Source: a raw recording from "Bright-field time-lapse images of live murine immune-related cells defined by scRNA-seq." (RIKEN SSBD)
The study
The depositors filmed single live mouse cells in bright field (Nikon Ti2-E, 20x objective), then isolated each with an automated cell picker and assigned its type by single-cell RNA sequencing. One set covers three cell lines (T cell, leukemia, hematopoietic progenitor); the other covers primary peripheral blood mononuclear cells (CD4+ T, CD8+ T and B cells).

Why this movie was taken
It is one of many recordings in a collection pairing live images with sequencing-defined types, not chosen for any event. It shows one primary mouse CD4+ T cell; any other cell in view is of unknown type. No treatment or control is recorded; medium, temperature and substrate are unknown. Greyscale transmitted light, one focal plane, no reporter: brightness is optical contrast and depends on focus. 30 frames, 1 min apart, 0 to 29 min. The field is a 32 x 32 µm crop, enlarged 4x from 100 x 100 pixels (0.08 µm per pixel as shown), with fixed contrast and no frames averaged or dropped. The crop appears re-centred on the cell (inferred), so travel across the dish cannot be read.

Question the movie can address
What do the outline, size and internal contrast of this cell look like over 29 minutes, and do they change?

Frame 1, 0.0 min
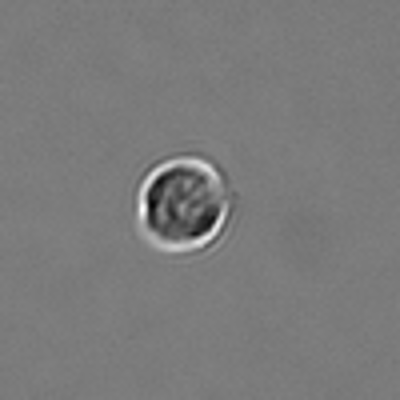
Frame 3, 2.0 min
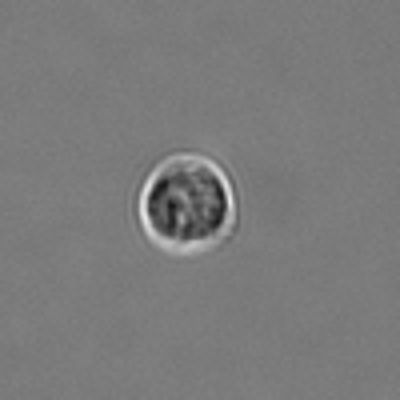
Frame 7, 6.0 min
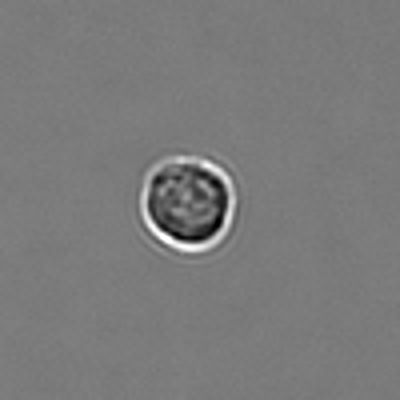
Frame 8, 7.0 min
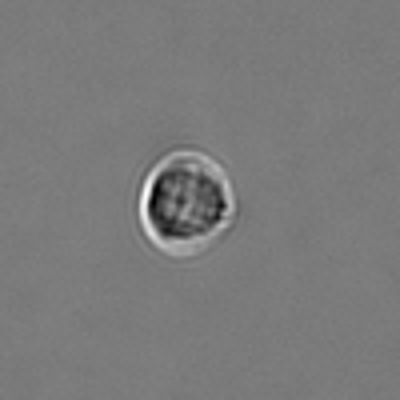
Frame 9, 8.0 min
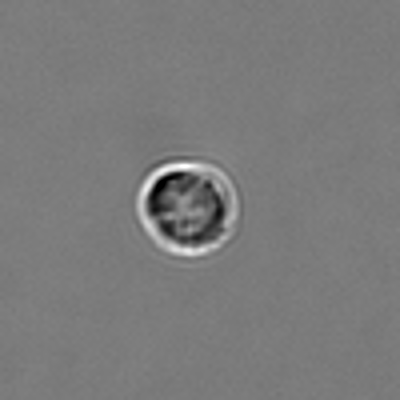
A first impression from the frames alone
Pointed and ragged projections stay on the leading half although every shape reverts. Seen: nearly every pointed, ragged or dark-filled irregularity lies on one half of the outline or at its edge. This covers the weak rim and speck at 0 min, the corner at 7 min, the point at 9 min, the cap at 11 min, the sheet at 12 min, the corner at 13 min, the weak rim at 15 min, the fold at 17 min, the stalk and hand-mirror shape at 19 and 20 min, and the ragged protrusion at 24 min. The stubs at 10, 14 and 18 min and the spike at 16 min sit near the borders of that half. The only hint of a projection on the opposite half is the speck at 28 min. Smooth pale caps do appear elsewhere (13, 17 and 24 min). By eye, the preferred half also faces the net direction of travel, judged from the faint background smudge. Inference: the notes concluded there is no lasting polarity because each shape reverts, but the cell may keep a hidden polarity axis and repeatedly try to protrude along it. A freely tumbling cell should not keep one preferred side in the dish frame. A steady flow or tilt that orients a lopsided cell is the main alternative.

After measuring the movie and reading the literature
T cell's brief projections favour one side
In one mouse CD4+ T cell, 12 of 13 repeatably scored short-lived projections lay on the half facing its overall drift, but a smooth round B cell from the same dataset drifted in a similar direction, so the drift does not show that the T cell was steering.

The test the finding asked for, beads or other cells on the same plate, could not be run. What follows concerns one cell, with five others for comparison.

This CD4+ T cell is round most of the time but briefly throws out points, stubs, a stalk and a ragged sheet. The first reader proposed that these keep to the half facing its travel, and that a hidden polarity axis persists.

Travel can be measured: background texture fixes each crop's position, and the cell moved 38 um at -41 degrees, to the lower right. I scored projections twice with frames shuffled, rotated and flipped. Thirteen frames were scored both times; they cluster around -21 degrees (R=0.60), and 12 of 13 face travel, also when travel is taken only from steps without projections. Re-centring and enlarging the crop do not rotate it, so they should not create this. The bias is modest: spaced events give p=0.06-0.14, slow turning gives 0.01-0.16, and an automated outline measure is weaker and unspecific. Weak-rim frames are no evidence, because smooth frames and a B cell are dim on one fixed side. The 16 min spike points to the rear.

Other cells divide. Orientation-hidden scoring gives 12 of 16 leading in a plate7 CD4+ cell, 10 of 12 in plate6, and only 3 of 17 in plate5. A CD8+ cell had too few projections, and a B cell had none.

The main obstacle is travel itself. All six cells moved into the same arc (R=0.93, p=0.001), including the smooth B cell, which slid 61 um and stopped without changing shape. 'Leading' may therefore mean 'downstream'. In the main cell, projections do not predict the next step (cos -0.06 against a null of 0.25). In the plate7 and plate6 cells they do (p=0.025 and 0.041), which favours protrusion-led movement there, although in plate7 this vanishes once mean drift is removed. The plate5 cell shows that flow alone does not orient every cell.

Remembered fronts are established in amoeboid cells including neutrophils (PMC7877599), and naive CD4+ T cells swim and are washed along by flow (PMC10562802). Left as new is only whether such memory survives rounding, which this movie cannot separate from drift.

Verdict: angular bias seen, modest; cause untested. Inference: ordinary intermittent sidedness plus common drift is likeliest, passive orientation next. Beads and several cells in one plate 4 field, at shorter intervals, with a rear or centrosome marker, would decide. The source paper was not found.

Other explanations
1. Steady flow or tilt orients a lopsided cell or trails projections downstream (about 0.30). For: 6/6 cells share the drift arc, including the B cell; in 3/4 CD4+ cells projections lie mostly downstream. Against: plate5 projections lie upstream (14/17 in the rear half, and opposite to the preceding step, cos -0.78), as a trailing tail would; plates differ and no bead or same-plate cell exists.
2. Hidden lasting polarity axis surviving rounding and powering travel (about 0.15). For: clustering returns after round frames in both halves (6/6, 6/7) and holds with projection-free travel (12/13). Against: projections do not predict the main cell's next step (-0.06); the 16 min spike is at the rear; spaced events are not significant (p=0.06-0.14).
3. Chance from a few slowly turning events (about 0.10). For: 8-9 spaced events; rho=0.7 null p_R=0.156. Against: alignment with travel p_V=0.002-0.034.
4. Optics or processing: explains the weak-rim items. Re-centring and 4x enlargement only shift and scale, no frames are averaged, and there is no projection through depth, so they should not create a preferred angle. They do not explain the stalk (19), hand-mirror (20) or ragged protrusion (24 min). One focal plane and 1 min sampling can hide events.

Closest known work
PMC7877599 (opened in part), the nearest: Short- and long-term memory of moving amoeboid cells. Same: most protrusions arise in a persistent front with a remembered polarity axis, in Dictyostelium, neutrophils, mesenchymal stem cells and a chytrid. Different: many timed pseudopods in displacing cells; no T cell in the passages read. Left as new: only whether such a bias survives full rounding in a weakly attached blood CD4+ T cell, which is not shown here.
PMC2668753 (opened in part): ordered pseudopods without cues in Dictyostelium; splitting near the last one gives persistence, de novo ones are nearly random. Same kind of bias, other cell and time scale.
PMC10562802 (opened in part): human naive CD4+ T cells. Polarise and swim without adhesion (6.2 um/min) given CCL21, adhere intermittently, are washed away by flow; notes residual drift in gradient devices. Same cell class and confound; no protrusion-angle statistics in the passages read.
PMC3212573 (opened in part): swimming Dictyostelium extend pseudopods forward at about 3 um/min with persistent direction. Same geometry, other organism.
PMC2808253 (abstract only): nocodazole-treated T cells lose stable front and uropod, bleb and persist less. Related phenotype; no such treatment is recorded here.

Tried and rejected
First outline mask gave noise spurs and was replaced. Weak-rim angle as a polarity readout was rejected as optical. Unthresholded automated outline maximum was rejected: it clusters in the projection-free B cell. The 30 px search limit was reached in four other movies, so tracking was redone over lags 1-4. Centroid steps are biased by protrusions, so body-centre steps were used. Simultaneous stage drift: step correlations between movies are weak (-0.37 to 0.37), but movies may not be simultaneous, so slow drift is not excluded. Pass 2 comparison crashed after its main output, finished in a check. My earlier reading that plate6 showed no bias came from the automated measure; orientation-hidden scoring gave 10/12 leading, and I changed it.

